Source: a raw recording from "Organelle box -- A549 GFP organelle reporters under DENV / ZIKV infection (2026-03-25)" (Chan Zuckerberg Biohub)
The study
Live human A549 lung adenocarcinoma cells, each well carrying one GFP-tagged organelle marker, were imaged in 3D on a spinning-disk confocal every 6 h in two uninfected wells, a dengue-virus well and a Zika-virus well.

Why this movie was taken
It is one of nine dengue fields (well C1) with this marker, part of a systematic collection and not chosen for what it shows. Left: GFP-tagged NPM1, a nucleolus marker, as the archive's maximum projection, which may not span the cells' whole depth. Right: label-free phase of the same field, one plane. Scale 0.353 µm per pixel. Four frames, at 0, 6, 12 and 18 h after the first; filming began a few hours after virus was added, dose not given. No channel reports which cells are infected. Cells can move, divide or detach unseen between frames. GFP is shown with gamma 0.7 and fixed contrast; the brightest parts can saturate. Bleaching, drift and focus are uncorrected. Fields of one well may overlap and are not independent replicates.

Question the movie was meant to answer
Do the NPM1 signal, the nuclei, or the number and appearance of the cells change over 18 h in the dengue-virus well, and does any change differ from uninfected wells?

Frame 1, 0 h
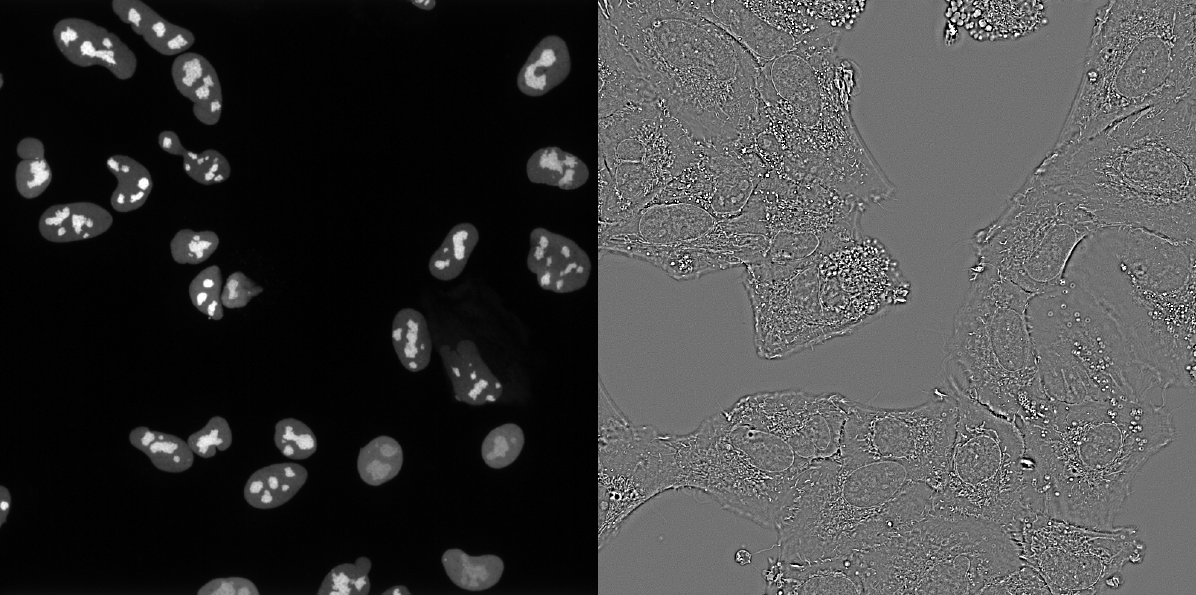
These A549 cells carry GFP-tagged NPM1, a protein that concentrates in the nucleolus's outer granular component, where ribosomal subunits are assembled. From other work, NPM1 forms a liquid-like condensate with ribosomal RNA and proteins and exchanges with a nucleoplasmic pool. Active rRNA synthesis tends to keep nucleoli irregular, whereas blocking it rounds them and can release NPM1 into the nucleoplasm. Dengue replicates on ER membranes in the cytoplasm, but its capsid protein can enter nucleoli, so the experiment asks whether infection disturbs this compartment.

Most nuclei now hold one to several lobed, sharply bounded nucleoli above a dimmer nucleoplasm, consistent with ongoing ribosome production. The population is already uneven: a few nuclei near the lower cell group show weak contrast between nucleolus and nucleoplasm, perhaps from a different cell-cycle stage, NPM1 redistribution or stress. Several nuclei are lobed or budded, and one cell in the right-hand group has a ragged nucleus with faint GFP in its cytoplasm, possibly a leaky nuclear envelope.

Most cells are flat and attached in islands with open gaps, while a few are packed with granules or vesicles and may be stressed. With no infection marker and filming starting hours after virus addition, none of this can yet be assigned to dengue.

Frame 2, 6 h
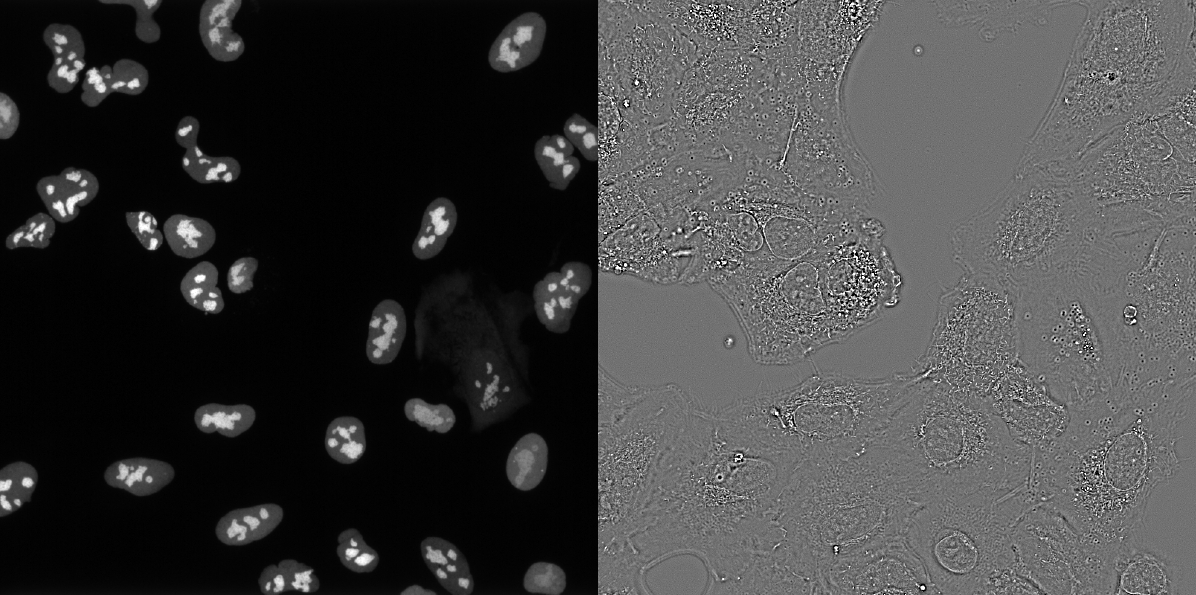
The clearest failure is in the right-hand cell whose nucleus already looked leaky: its nuclear barrier has probably now largely failed. GFP-NPM1 fills the flat cell body as a haze roughly three times stronger than at 0 h, and little nucleoplasm stands out around a cluster of small nucleolar fragments. The soluble pool has probably escaped, while NPM1 still bound in the nucleolar remnants stays behind. Mitosis also releases NPM1, but this cell is spread rather than rounded and was ragged 6 h ago, so envelope rupture fits better. Rupture need not kill: in other work nuclei regain their barrier within minutes to hours (PMC13618999).

Elsewhere, most nuclei keep bright, lobed nucleoli, giving no sign of a general block in ribosome production. A few weak-contrast nuclei remain; if they are the same cells, a brief cell-cycle stage is less likely. The blebbing, granular cell at the edge of the gap is no longer seen and a thin, flat lamella lies in its place, so it has either spread or moved out of view. One ruptured cell, abnormal from the start, cannot be attributed to dengue; uninfected cells of this line leak NPM1 in the same way.

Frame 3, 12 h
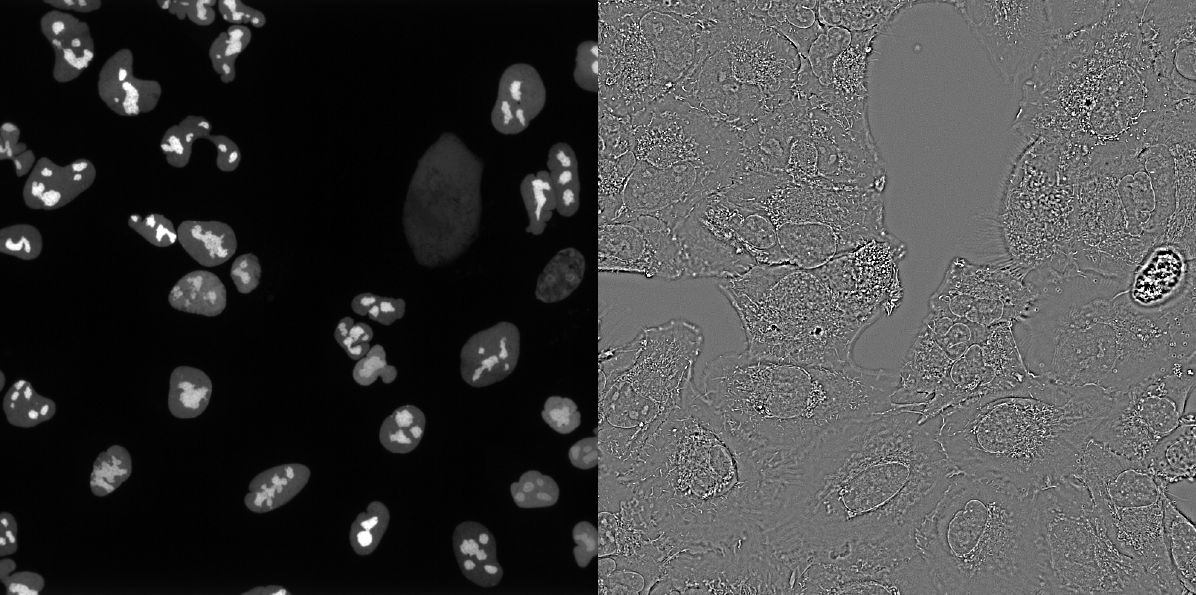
At least one cell has now dispersed its NPM1. In the right-hand group, a cell with a pulled-in, fringed margin is filled with faint GFP, with no nucleus or nucleoli. It occupies the spot where an intact nucleus sat at 6 h, and its summed GFP is close to that nucleus's, so NPM1 seems redistributed rather than lost. Mitotic entry, which dissolves nucleoli and the nuclear envelope, is the best candidate, and uninfected fields contain similar cells, some with a chromosome-plate-shaped shadow.

The haze of the ruptured cell is gone. A similarly flat cell in its territory now holds an intact nucleus with slender nucleoli, so the cell may have resealed and reimported NPM1, unless a neighbour's nucleus moved in. Beside it lies a shrunken, densely granular, probably dead body with dim, mottled GFP. It lies close to where a neighbour's nucleus sat at 6 h, so either cell could be its source.

At the lower edge of the upper-left island, a nucleus has enlarged and traded sharp nucleoli for fainter pieces in a brighter nucleoplasm, consistent with prophase or stress. Where one nucleus stood mid-field, two similar ones now lie beside a weak-contrast one, probably an unseen division plus a neighbour moving in. Weak-contrast nuclei persist, several now at lower right, favouring a lasting cell state. Most cells keep lobed nucleoli and remain spread, so no field-wide dengue effect is evident.

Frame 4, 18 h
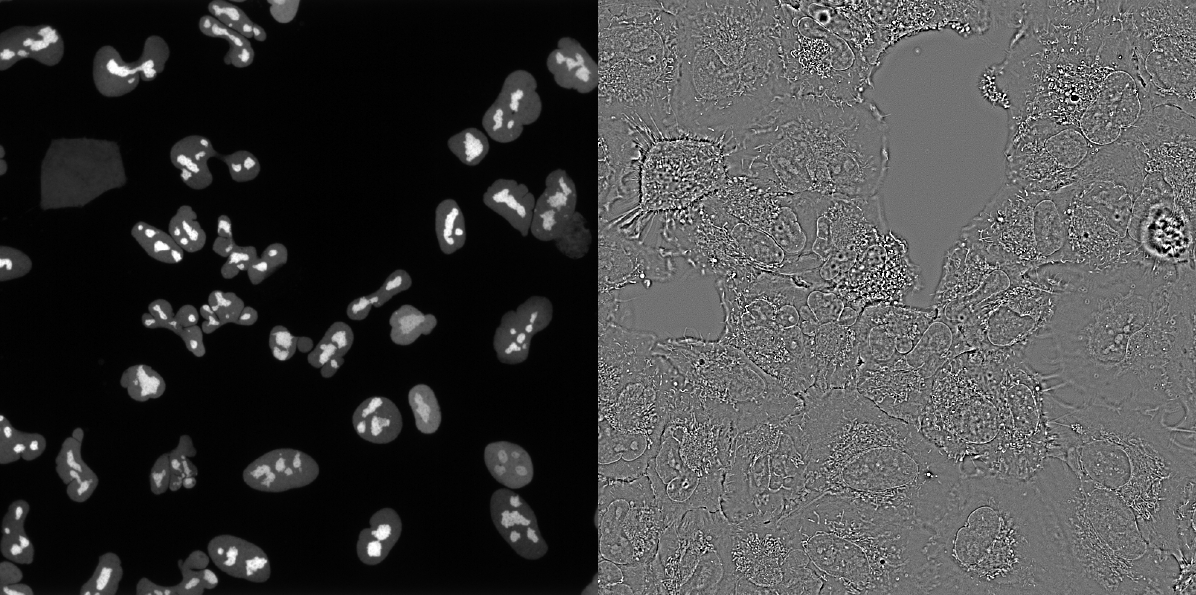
The cells are probably still cycling. The right-hand cell that had dispersed its NPM1 at 12 h has no haze left; two small nuclei with compact, bright nucleoli now lie near its place, about 120 and 150 µm² against roughly 190 µm² for the nucleus there at 6 h. They are probably its daughters, with NPM1 reassembled into nucleoli, which favours mitosis over collapse. A different cell, in the upper-left island, now shows the same state: even, faint GFP, no nucleus, and a pulled-in margin with retraction fibres, where a nucleus with sharp nucleoli sat at 12 h.

Strongly lobed nuclei have become more conspicuous mid-field. Two lie side by side where the enlarged, weak-contrast nucleus sat at 12 h, perhaps its daughters, which would favour prophase over stress. A lower-left nucleus is broken into lobes with dim NPM1 fragments. Most lobes still hold sharp nucleoli, so nuclear shape is disturbed more than nucleolar assembly.

The flat cell in the ruptured cell's territory keeps an intact nucleus, while the granular, probably dead body persists. Neighbours have spread and narrowed the gaps. Lobing predates this interval, and uninfected fields that fill up in the same way also show more deeply lobed nuclei at 18 h, so it is more likely a trait of these cells or of crowding than a sign of dengue.

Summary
NPM1 condenses in nucleoli while ribosomes are being made, and exchanges with a dimmer nucleoplasmic pool. From other work, it disperses when nucleoli come apart in mitosis and moves into the nucleoplasm under nucleolar stress (PMC5133708). From 0 to 18 h, most of these A549 cells kept sharp, irregular nucleoli, consistent with continued ribosome production; the typical nucleolus-to-nucleoplasm contrast stayed between 5 and 6 in every frame.

A flat right-hand cell leaked GFP-NPM1 at 0 h and about three times more at 6 h, leaving nucleolar fragments behind. At 12 and 18 h an intact nucleus with slender nucleoli occupies a similarly flat cell there, so it may have recovered. A dead-looking granular body seen beside it from 12 h may come from a neighbour.

One cell had dispersed its NPM1 at 12 h, and two compact nuclei lay nearby at 18 h, probably daughters. Another cell was dispersed at 18 h. Visible nuclei rose from just under 30 to about 40 as gaps narrowed, through division, immigration or both. Lobed nuclei became more conspicuous by 18 h.

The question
NPM1 stayed nucleolar in most cells in all four frames, with no field-wide redistribution. Individual changes were leakage (0 and 6 h), dispersal (12 and 18 h) and one probable death (12 and 18 h). Nuclear shape changed most, although budded nuclei were already present at 0 h. Cells became more crowded, with no mass detachment.

Compared with four fields from the two uninfected wells, no clear dengue effect emerges. Typical NPM1 contrast is the same there (about 5 to 6), and nuclei multiply similarly (about 1.7-fold here, 1.7- to 2.3-fold there by one automated count that can split lobed nuclei). Both uninfected wells contain leaky cells, and cells with dispersed NPM1 and weak-contrast nuclei occur in all four fields. Outlines with deep indentations, some of them touching neighbours, rose from about 17% to 38% of objects here and reached about the same level in the two denser uninfected fields, but not in the two sparse ones. Crowding or the cell line could therefore explain the lobing.

One weak lead is death: refractile, shrunken bodies number one here and three in a second dengue field at 18 h, with none clearly seen in the four uninfected fields at that time. The numbers are tiny, an uninfected field has a small dead-looking fragment at 0 h, infected cells are unmarked, and fields of one well are not independent. An early or modest dengue effect remains possible.

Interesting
1. The leaky cell may have resealed its nucleus and recaptured NPM1 between 6 and 12 h, within the minutes-to-hours range known for rupture repair (PMC13618999). Confidence is low to moderate, because replacement by a neighbour could look similar. Imaging every few minutes with a nuclear-import reporter and a marker of envelope repair, such as BAF or ESCRT-III, would test this.

2. A dumbbell-shaped nucleus in the upper-left island appears in every frame, with nucleoli in both lobes and a neck that is narrow from 0 h and thread-like by 12 to 18 h. It could be an unresolved chromatin bridge or a lamina defect that still permits nucleolar assembly. Its persistence is fairly secure, its cause unknown. DNA and lamin staining with lineage tracking would help.

3. Three to five weak-contrast nuclei occur in every frame without becoming commoner, and uninfected fields hold none to eight, so dengue is not needed to produce them. They may mark low rRNA synthesis, stress, or different reporter expression. Confidence is low. Nascent-RNA labelling, endogenous NPM1 staining and dengue antigen staining in the same cells would separate these.

